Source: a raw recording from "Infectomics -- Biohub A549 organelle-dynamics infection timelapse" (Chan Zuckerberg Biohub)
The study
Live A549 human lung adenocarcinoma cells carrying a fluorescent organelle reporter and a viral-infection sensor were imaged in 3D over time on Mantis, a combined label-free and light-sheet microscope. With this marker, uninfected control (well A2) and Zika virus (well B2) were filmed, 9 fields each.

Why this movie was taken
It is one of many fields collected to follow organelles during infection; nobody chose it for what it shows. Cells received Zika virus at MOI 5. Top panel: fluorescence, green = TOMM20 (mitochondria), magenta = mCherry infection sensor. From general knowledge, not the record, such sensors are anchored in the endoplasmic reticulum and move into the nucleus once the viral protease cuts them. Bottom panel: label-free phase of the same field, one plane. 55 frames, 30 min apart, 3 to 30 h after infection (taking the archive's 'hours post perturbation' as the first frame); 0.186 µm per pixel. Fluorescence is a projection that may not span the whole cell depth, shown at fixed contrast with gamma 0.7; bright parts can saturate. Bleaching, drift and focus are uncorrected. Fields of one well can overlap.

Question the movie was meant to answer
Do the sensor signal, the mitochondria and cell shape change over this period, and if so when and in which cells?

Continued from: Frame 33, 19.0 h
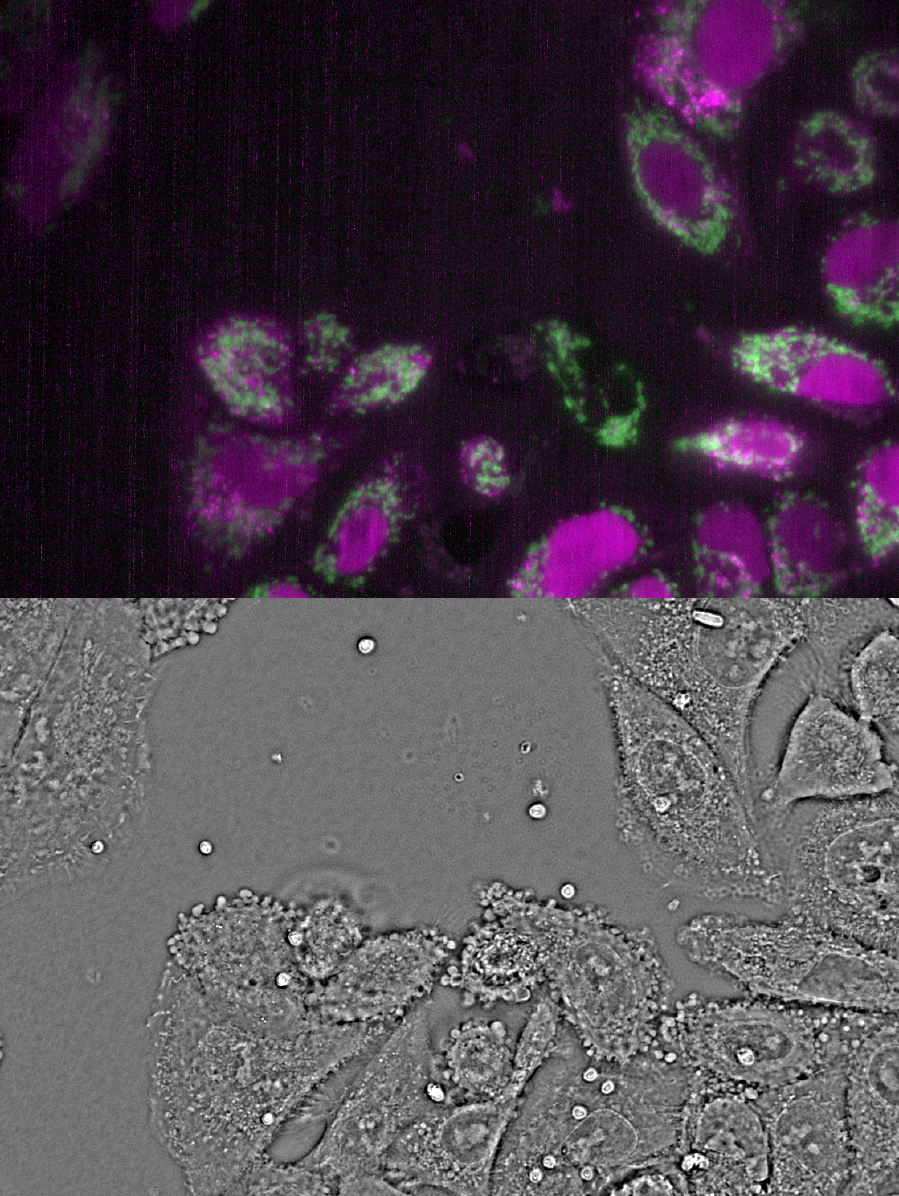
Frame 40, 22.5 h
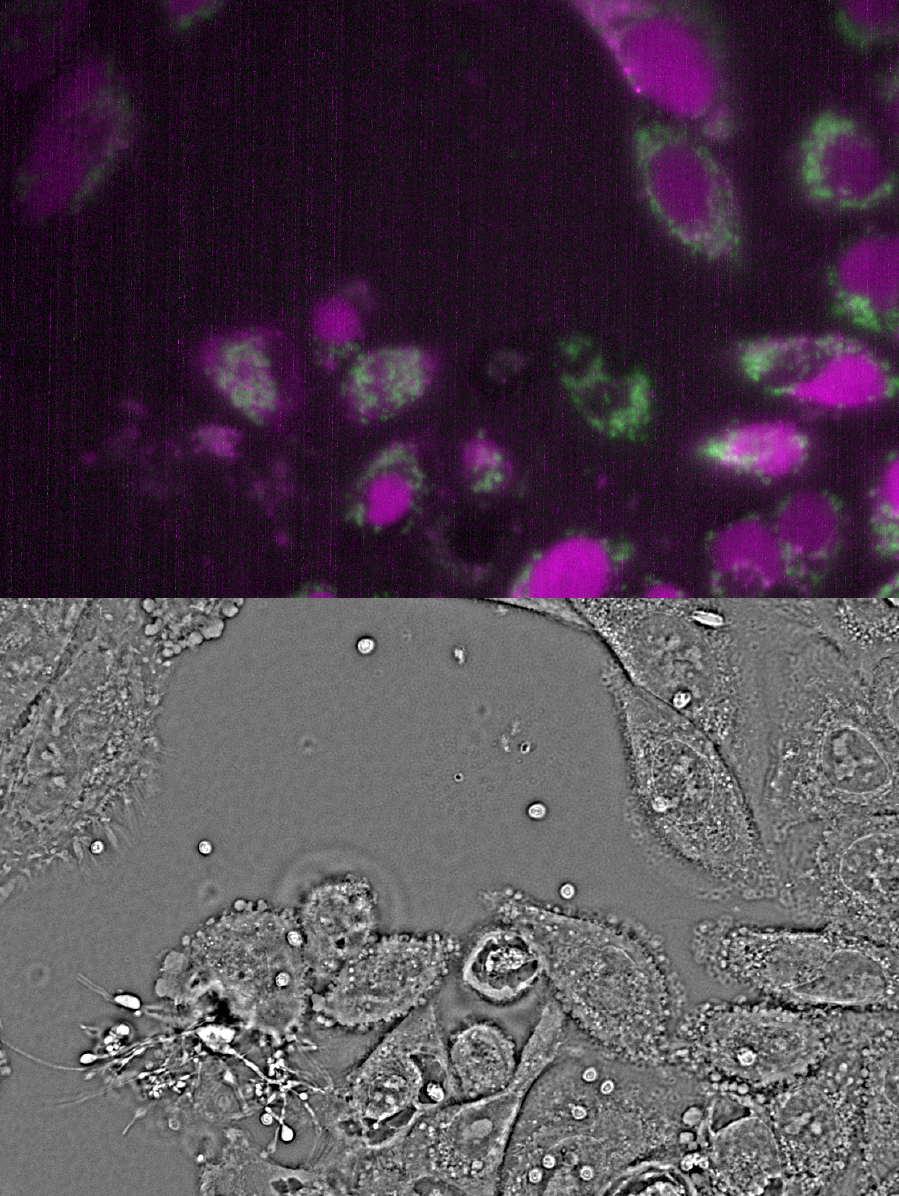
The flat cell at the lower island's left edge dies, the first clear death in this field. Still spread at 19.5 h, it contracts into a blebbing body by 20.0 h, losing most TOMM20 signal while diffuse sensor remains. By 20.5 h it has broken into a mass of beads, and by 22.5 h thin, beaded strands radiate from it. Apoptotic disassembly fits best, with actomyosin contraction driving the early blebbing. Its nucleus had been filling with sensor since about 12 h, so infection some 8 h before collapse is likely, though not proven as the cause.

The nearly reporter-free cell stays shrunken and becomes sharply rounded, making death likelier than reversible contraction.

Sensor jumps in the narrow lower-island cell's nucleus by 20.5 h, while the elongated cell's, already bright, levels off with its mitochondria retained. The upper island's top cell and the migrating cell keep gaining. Two small rounded cells also gain a sensor patch beside their mitochondria, though rotation or thickness could contribute. In the upper island, a right-margin nucleus fills after its cell re-spreads, through cleavage or post-mitotic re-import.

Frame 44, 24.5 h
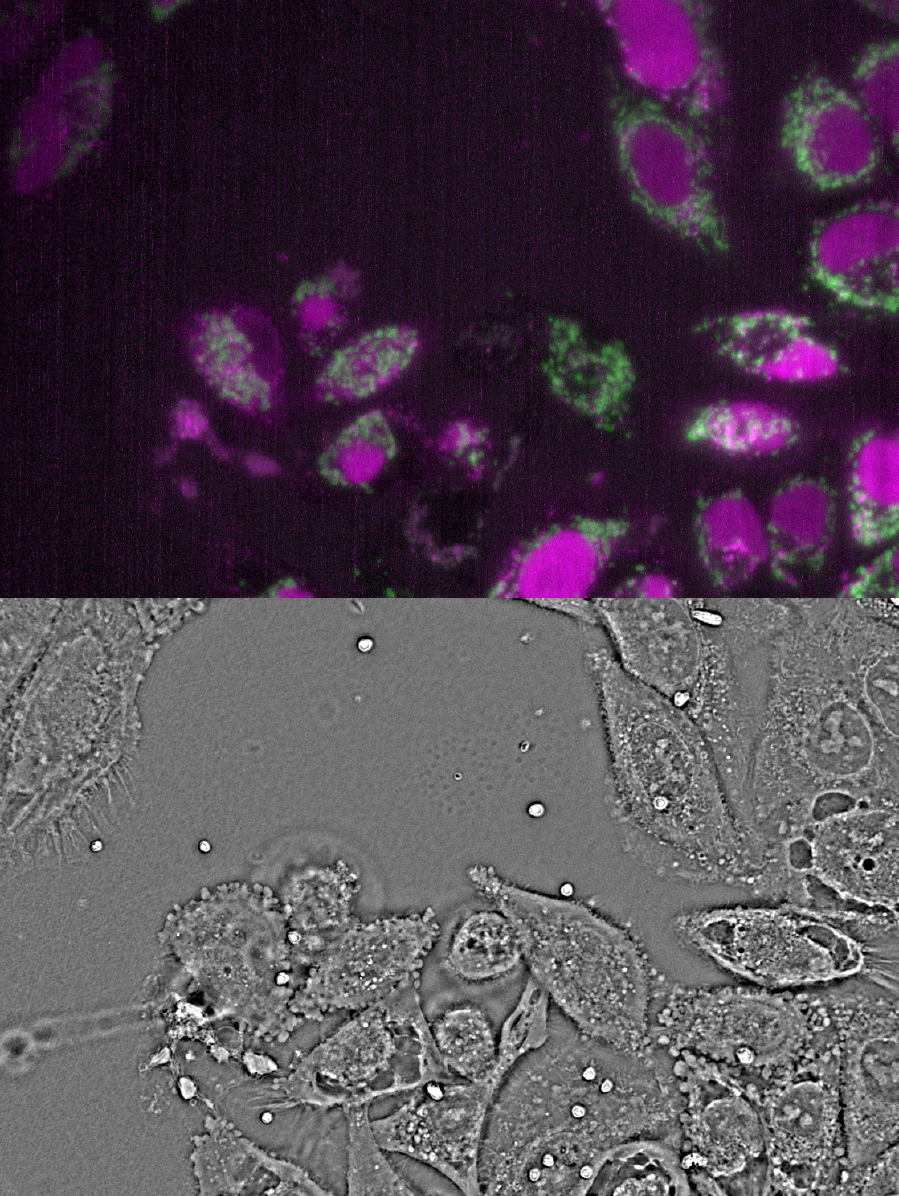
Several infected-looking cells now show what may be cytopathology: contraction with large clear compartments. By 24.0 h the sensor-bright cell above the elongated one is sharply edged, and by 24.5 h wide clear spaces flank its body while its sensor-filled nucleus shrinks and its TOMM20-labelled mitochondria look separated into grains, though sharper focus may contribute. At the right margin, the upper island's lower cell, a nuclear-sensor candidate since about 11 h, develops smooth, vacuole-like compartments around its edge, without losing its mitochondria. Zika drives ER-derived vacuolation in other cells (PMC6971992), but fluid-filled blebs, macropinosomes or gaps left by retraction could look similar.

In the elongated cell, mitochondria spread over the nucleus and the solid sensor fill becomes mottled, so its nuclear gain is no longer clearly rising. One third-division daughter has an indented nucleus with a bright sensor spot in the notch. In Zika-infected A549 cells, replication vesicles and modified ER cluster at the centrosome beside the nucleus (PMC13288479), which would look like this, but so could a lysosome; both daughters also contract and bead.

The dead cell's strands collapse into a few sensor-positive fragments, confirming disassembly. The sensor-poor cell stays spread with its mitochondria intact, so injury remains uneven.

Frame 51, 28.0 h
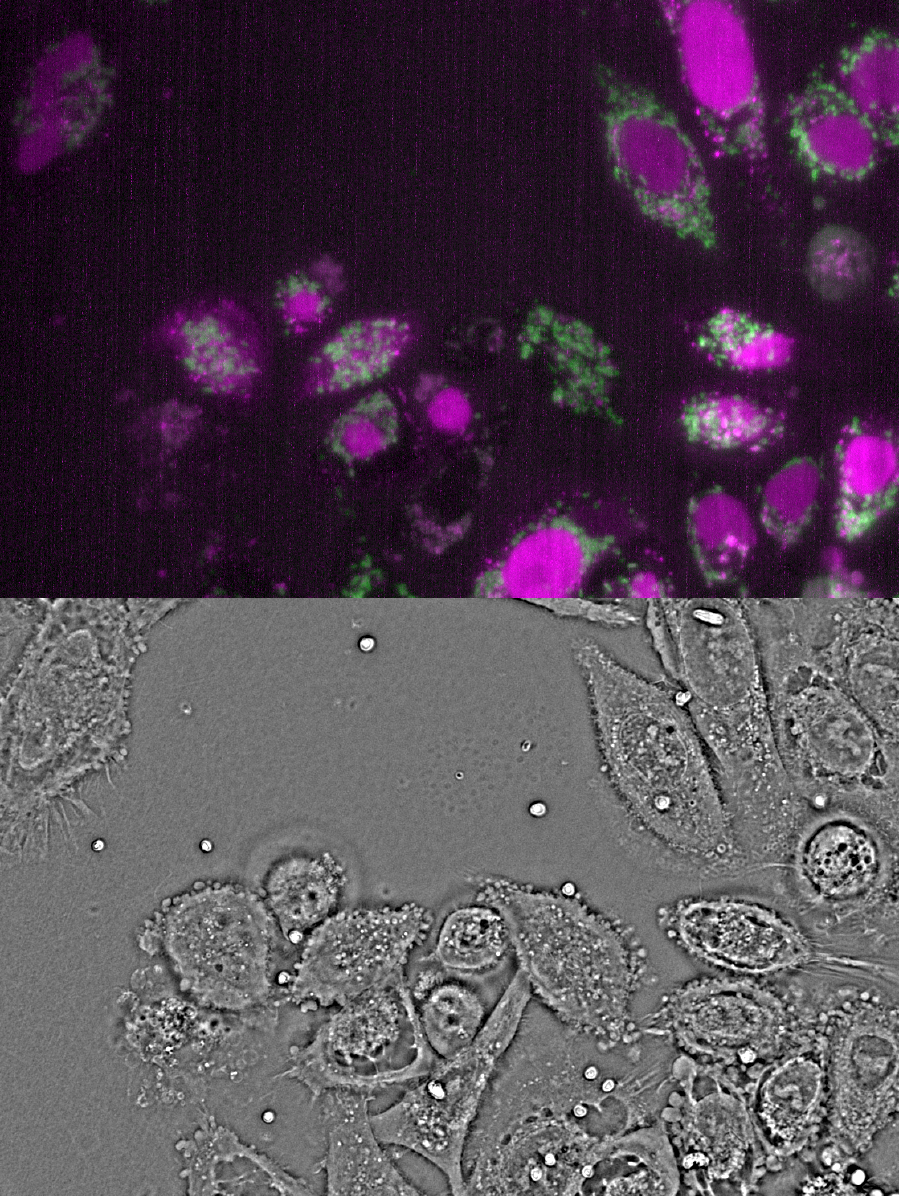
The upper island's lower cell, now at the right margin, dies, the second clear death. Still spread at 25.0 h, it contracts and blebs heavily by 25.5 h, then becomes a smooth, granular sphere by 27.0 h. Its TOMM20-labelled mitochondria give way to diffuse haze, and its filled nucleus to a few sensor puncta. Apoptotic contraction followed by loss of mitochondrial integrity fits best. Some 15 h of nuclear sensor gain and large compartments before collapse make virus-induced death more plausible, though unproven. A cell at the lower-right corner shows similar diffuse TOMM20 by 28.0 h.

The sensor-bright cell above the elongated one survives: its clear compartments shrink and its nuclear patch, absent at 26.0 h, returns by 27.0 h, probably after nuclear movement or a focus change. Its vacuole-like spaces were therefore not immediately lethal. The long-standing diffuse cell, brightest-nucleated of the early cells, opens a clear compartment in its spread cytoplasm at 26.5 h that enlarges by 28.0 h, so this change recurs among sensor-filled cells.

The first division's lower daughter, rounded for many hours, loses nearly all its TOMM20 signal by 26.5 h without breaking up, and its scattered sensor gathers into a round, probably nuclear body by 27.0 h.

The first dead cell's fragments fade into debris, suggesting secondary lysis. The sensor-poor cell's margin beads further, but its mitochondria persist.

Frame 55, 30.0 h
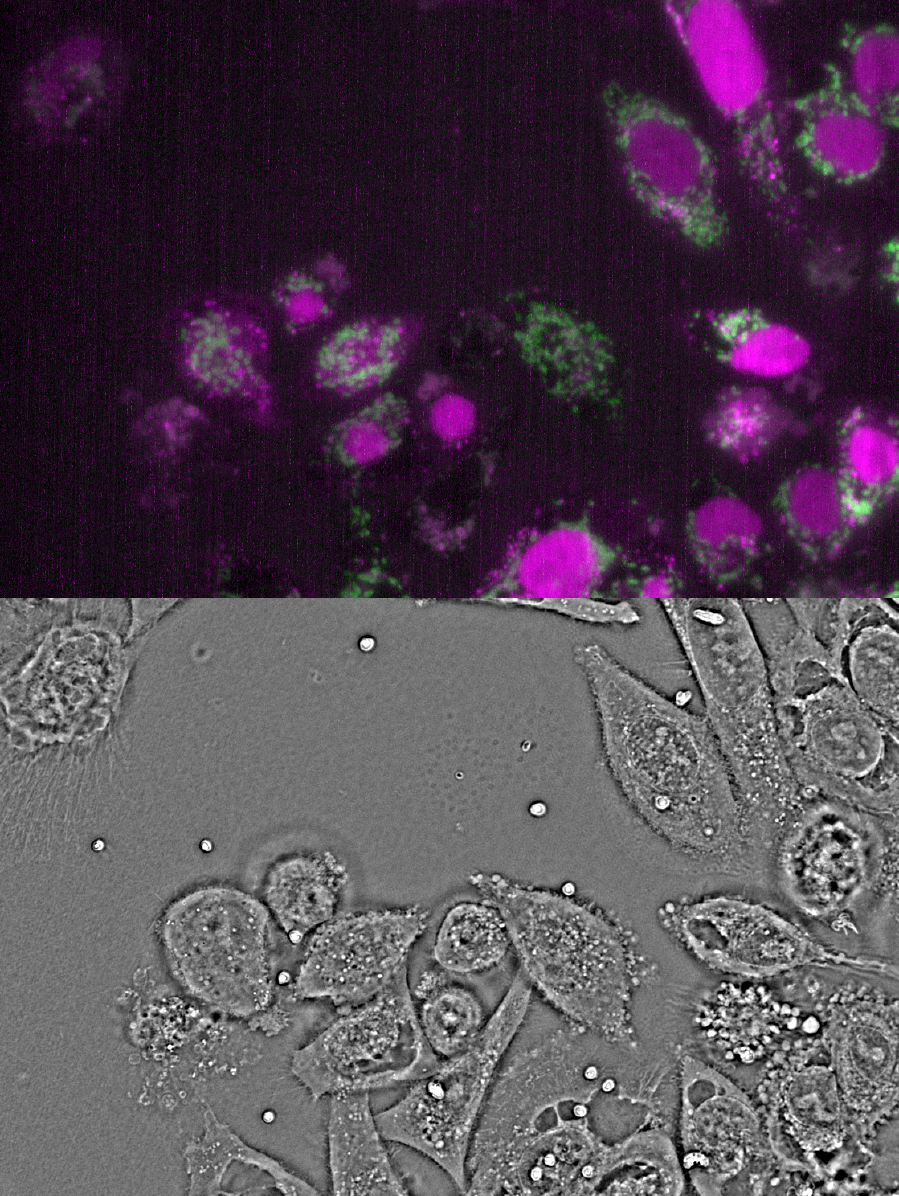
The elongated cell, a long-standing candidate for viral protease activity, dies here. Its shape and mitochondria are little changed at 28.5 h. By 29.0 h it contracts, concentrating sensor and TOMM20 into a compact body, and by 29.5 h it has burst into blebs, with organised mitochondria gone and sensor dispersing. At 30.0 h it is a cluster of beads, fitting apoptotic disassembly within about an hour. Its earlier nuclear gain makes infection a plausible cause, though unproven.

The sensor-bright cell above it survives: its nuclear patch enlarges and brightens while mitochondria crowd one pole, strengthening the case for cleavage, although nuclear rotation could contribute. The long-standing diffuse cell also survives with its nucleus at about five times its early signal, while the clear compartments in its cytoplasm multiply and the largest reaches roughly 10 µm. The earlier dead sphere wrinkles and loses its TOMM20 haze, suggesting secondary lysis.

The upper-left cell, whose nucleus had filled with sensor, contracts abruptly by 30.0 h, leaving retraction fibres; mitosis, reversible contraction or early death remain possible. The sensor-poor cell keeps its mitochondria. Late injury is thus asynchronous. In the cells that fragment, mitochondrial organisation goes with the collapse, whereas the rounded lower daughter stays whole with almost no TOMM20 left.

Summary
Incoming Zika RNA is translated at the ER, and the viral protease presumably cuts the sensor, freeing mCherry to enter nuclei. These A549 cells start as mostly spread islands with dense perinuclear TOMM20-labelled mitochondria and largely dark nuclei. Divisions become visible at 3.5, 7.5, 13.0 and probably 19.0 h, with another likely at 9.0 h, so the host cell cycle continues after virus addition. Nuclear sensor begins to climb at about 8–10 h in the long-standing diffuse cell, the elongated cell and the upper island's lower cell, at about 12 h in the left flat cells, and later in the oval upper-island cell. By 16–19 h most reporter-bearing cells have filled nuclei, and the brightest reach about five times their early signal. Free-edge cells contract and bleb more from 15.5 to 19.0 h. Three cells with filled nuclei then die asynchronously: the left flat cell contracts at 20.0 h and is beads by 20.5 h, the upper island's lower cell contracts at 25.5 h and is a sphere by 27.0 h, and the elongated cell fragments at 29.0–30.0 h. Large clear compartments appear in several survivors from 24 h. Survivors keep mitochondria, but mostly sparser, dimmer and more granular.

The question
Yes, for the sensor. Sensor-filled nuclei detected with one fixed criterion go from none at 3 h to 3 at 9.5 h, 7 at 12.5 h and about 10 from 16 h on. A second infected field behaves alike, while two uninfected control fields stay at 0–2 until late, with 4 at most, and keep dark nuclei in sensor-bright cytoplasm. The rise is therefore associated with infection, and its start near 8–10 h matches a similar dengue reporter (PMC9640912). Shape changes early through mitosis and motility; lasting contraction and death come from about 18 h. TOMM20 signal per cell area falls by about two thirds here and half in the second infected field, and stays low; in controls it dips by about a third and recovers by 30 h, so bleaching or drift explains only part. Each condition is one well and infection has no direct marker, so Zika as the cause of individual deaths remains unproven.

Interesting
1. Division resets the sensor but does not stop the response. The third dividing cell loses its faint nuclear signal at 12.5–13.0 h; its daughters regain the parental level by 13.5–14.0 h, then reach about three and two times that level by 19.0 h. Re-import of soluble mCherry followed by new cleavage is likely (moderate confidence). Test with a chromatin marker, a cleavage-resistant sensor and lineage tracking.

2. Nuclear sensor does not predict when a cell dies. The three dying cells collapse roughly 8, 15 and 19 h after their nuclei start to fill, while the long-standing diffuse cell, earlier and brighter, survives to 30.0 h with growing clear compartments. Differences in viral load or stress tolerance are possible (high confidence in the contrast, low in its cause). Test by correlating sensor kinetics with viral RNA and live caspase activity, with and without caspase inhibition.

3. The first division's lower daughter loses almost all TOMM20 between 21.5 and 28.0 h without fragmenting, and shows a compact, sensor-filled nucleus from 27.0 h. Mitochondrial clearance could precede lysis, or its mitochondria may lie outside the imaged depth (low confidence). Test with full-depth volumes, a matrix marker, membrane-potential dye and mitophagy inhibition.

